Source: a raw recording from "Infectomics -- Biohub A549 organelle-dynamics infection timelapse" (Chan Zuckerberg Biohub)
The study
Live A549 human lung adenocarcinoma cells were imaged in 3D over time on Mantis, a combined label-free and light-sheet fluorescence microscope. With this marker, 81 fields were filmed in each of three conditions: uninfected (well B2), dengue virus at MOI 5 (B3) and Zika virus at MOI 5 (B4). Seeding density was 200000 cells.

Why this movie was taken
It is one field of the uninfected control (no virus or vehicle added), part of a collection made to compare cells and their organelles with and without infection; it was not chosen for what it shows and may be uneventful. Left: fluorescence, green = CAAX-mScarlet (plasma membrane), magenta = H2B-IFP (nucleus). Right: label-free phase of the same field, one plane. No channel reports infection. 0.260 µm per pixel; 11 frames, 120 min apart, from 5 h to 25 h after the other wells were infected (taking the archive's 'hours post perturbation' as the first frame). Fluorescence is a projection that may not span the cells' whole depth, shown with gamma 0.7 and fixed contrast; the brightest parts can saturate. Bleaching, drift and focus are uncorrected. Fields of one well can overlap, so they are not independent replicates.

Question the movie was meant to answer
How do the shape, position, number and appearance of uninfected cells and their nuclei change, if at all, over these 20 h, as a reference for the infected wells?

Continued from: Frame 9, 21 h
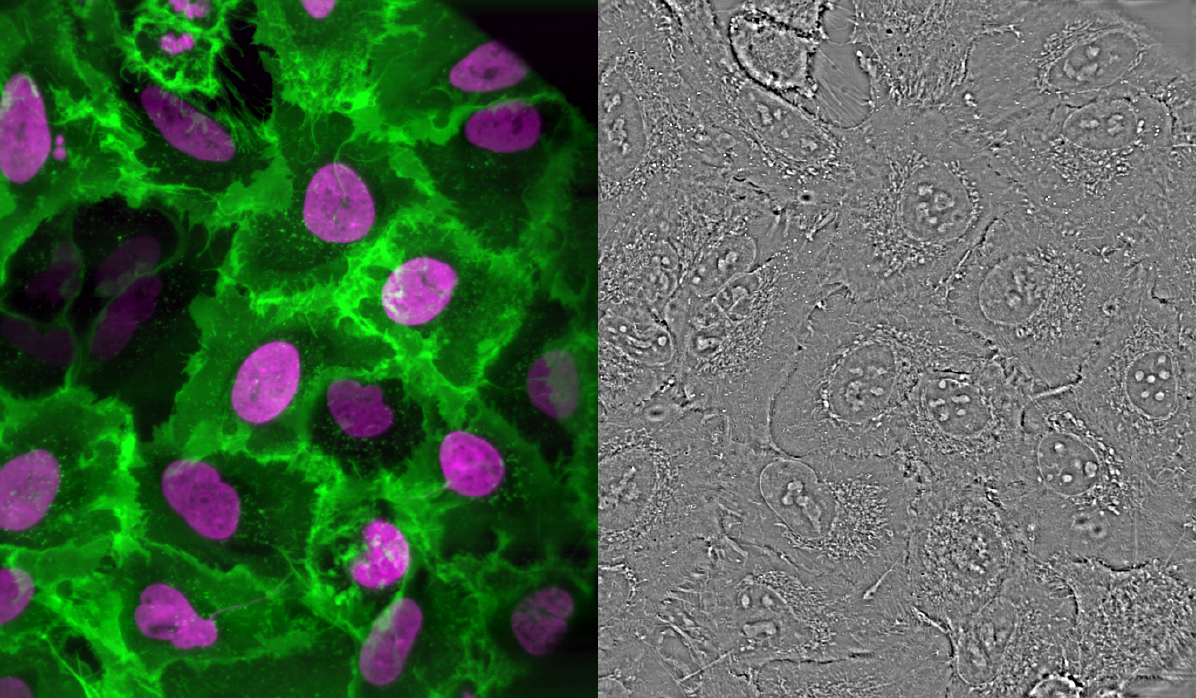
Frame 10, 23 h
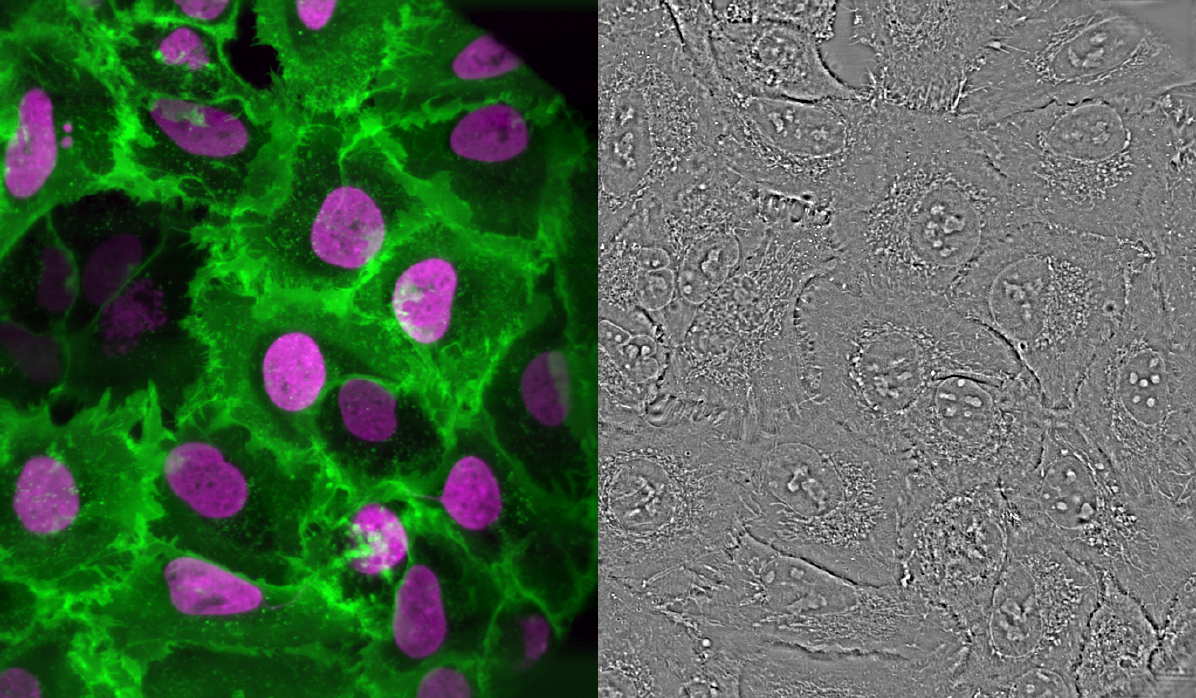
Another of the weakly labelled cells is entering mitosis, in an earlier stage than the one caught at 19 h. It is the cell with the partitioned nucleus; its H2B now resolves into short, curled threads with a ragged edge, and phase has lost the nuclear outline and nucleoli. Late prophase or prometaphase fits, since the cell is still spread. All its nuclear compartments condense together, as expected of one lobed nucleus or of several nuclei sharing one cytoplasm. Its membrane-bordered neighbours remain in interphase.

At the upper edge, the rounded cell has flattened and largely refilled the patch it vacated. Its visible chromatin forms a larger, notched nucleus and another lies at the field edge, favouring completed division over death.

The beak-shaped nucleus has become a smoother teardrop and keeps its H2B thread, now shorter and curved, and its sister keeps a stub, consistent with a broken bridge under little tension. The deeply notched nucleus in mid-sheet has smoothed to an oval with a small step, again showing reversible deformation. The two probable micronuclei persist.

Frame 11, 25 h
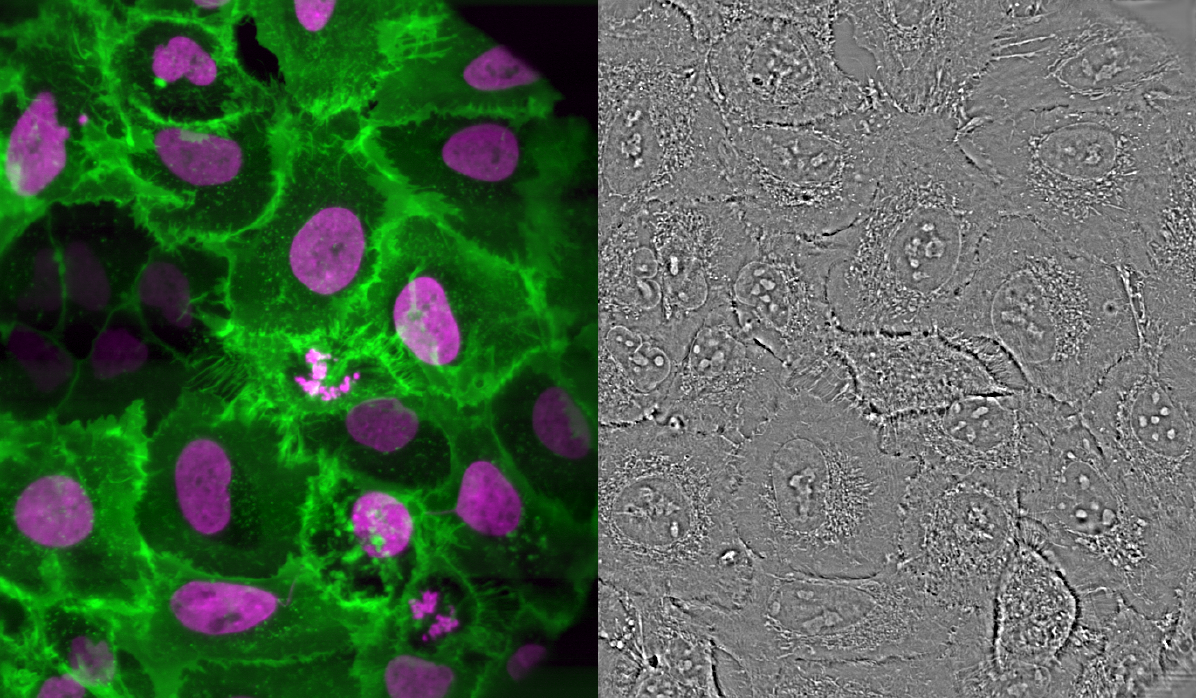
Two more cells are in mitosis, and the cell in early mitosis at 23 h has apparently divided. In mid-sheet and at the lower right, smooth interphase nuclei have been replaced by bright, clumped H2B. The mid-sheet chromosomes form an open arc or partial ring with outlying pieces, probably prometaphase chromosomes not yet aligned; those at the lower right form two ragged groups in one cell, either prometaphase or early separation. Both cells have drawn in to granular bodies with scalloped margins and no nuclear outline in phase; fine membrane fibres beside each probably keep it anchored. Early apoptotic fragmentation is less likely but not excluded.

Among the weakly labelled cells, two nuclei with nucleoli replace the threaded one, with a membrane-marked border between them, making five where four were clear. The cell that began with a partitioned nucleus has therefore still divided in two.

The upper-edge nucleus is larger but two-lobed, so re-formation after division can leave an irregular shape. The upper-left nucleus has become irregular, with only one H2B body clearly separate and the other against its edge. Both broken-bridge stubs persist. Without virus, then, the sheet still closes gaps, reshapes nuclei, divides and carries nuclear abnormalities.

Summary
These A549 cells build and maintain a sheet by crawling, remodelling contacts and dividing. At 5 h they bordered bare substrate with spiky, ruffled margins and fine contacts across it. Those contacts had widened by 7 h, CAAX-marked borders broadened by 9 h, and the upper gap closed by 15 h, largely because one flank cell moved in. Cells then kept sliding past one another, and their nuclei indented, turned and smoothed again.

One cell divided between 5 and 7 h, but its sisters stayed joined: an H2B-positive bridge ran between them at 11 h, stretched to roughly 60–75 µm at 13–17 h, slackened by 19 h and had clearly broken by 21 h, leaving a stub on each. A mid-sheet cell almost certainly divided between 9 and 11 h, and its daughters respread and separated by 19 h. More divisions were caught late. A weakly labelled cell had condensed chromosomes at 19 h and was two cells by 21 h. A cell at the upper edge was rounded, probably in telophase, at 21 h, and had flattened by 23 h. A second weakly labelled cell showed threaded chromatin at 23 h and was two nuclei at 25 h, when two other cells had clumped, probably mitotic H2B.

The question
The movie answers it partly. Uninfected cells changed from a loose, gapped layer to a nearly continuous sheet (5, 11 and 15 h), and cells and nuclei moved by about a nuclear length or more within hours. Most nuclei stayed in interphase with nucleoli, but their outlines changed reversibly. Mitosis briefly replaced smooth nuclei with condensed H2B and spread cells with granular, sharp-edged bodies (19, 21, 23 and 25 h). Notches, a partitioned nucleus, probable micronuclei and a bridge also occurred without virus. Divisions added nuclei, but growth cannot be measured because cells cross the field edges and two-hour sampling loses some identities. No death was clearly identified. One field cannot set normal rates or show how infected wells differ.

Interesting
1. A chromatin bridge formed in the 5–7 h division and broke between 17 and 21 h, after roughly 10–16 h. Confidence is high for the bridge, because both sisters were followed, and low for what broke it. In other human cells bridges last about 10 h and actomyosin force is needed to break them [PMC7347108]; these sisters crawled apart, which fits. Imaging every few minutes with and without myosin inhibition, plus lamin, cGAS and DNA-damage markers, would test this.

2. The weakly labelled group is a set of separate cells, with CAAX-marked borders from 5 h onward and mitoses at different times (high confidence); it may be a small clone (low confidence). One cell kept a partitioned nucleus for at least 16 h and then divided in two. Whether it was one lobed nucleus or several small ones is unresolved; full-depth lamin imaging would tell.

3. Cells in probable mitosis stay moored by membrane fibres, at the upper edge at 21 h and beside both mitotic cells at 25 h. Confidence is moderate that they are retraction fibres, which in other cells help position the spindle and keep a memory of the interphase shape [PMC7614879], and low that they guide respreading here. Imaging integrins and actin, then cutting fibres by laser, would test this.

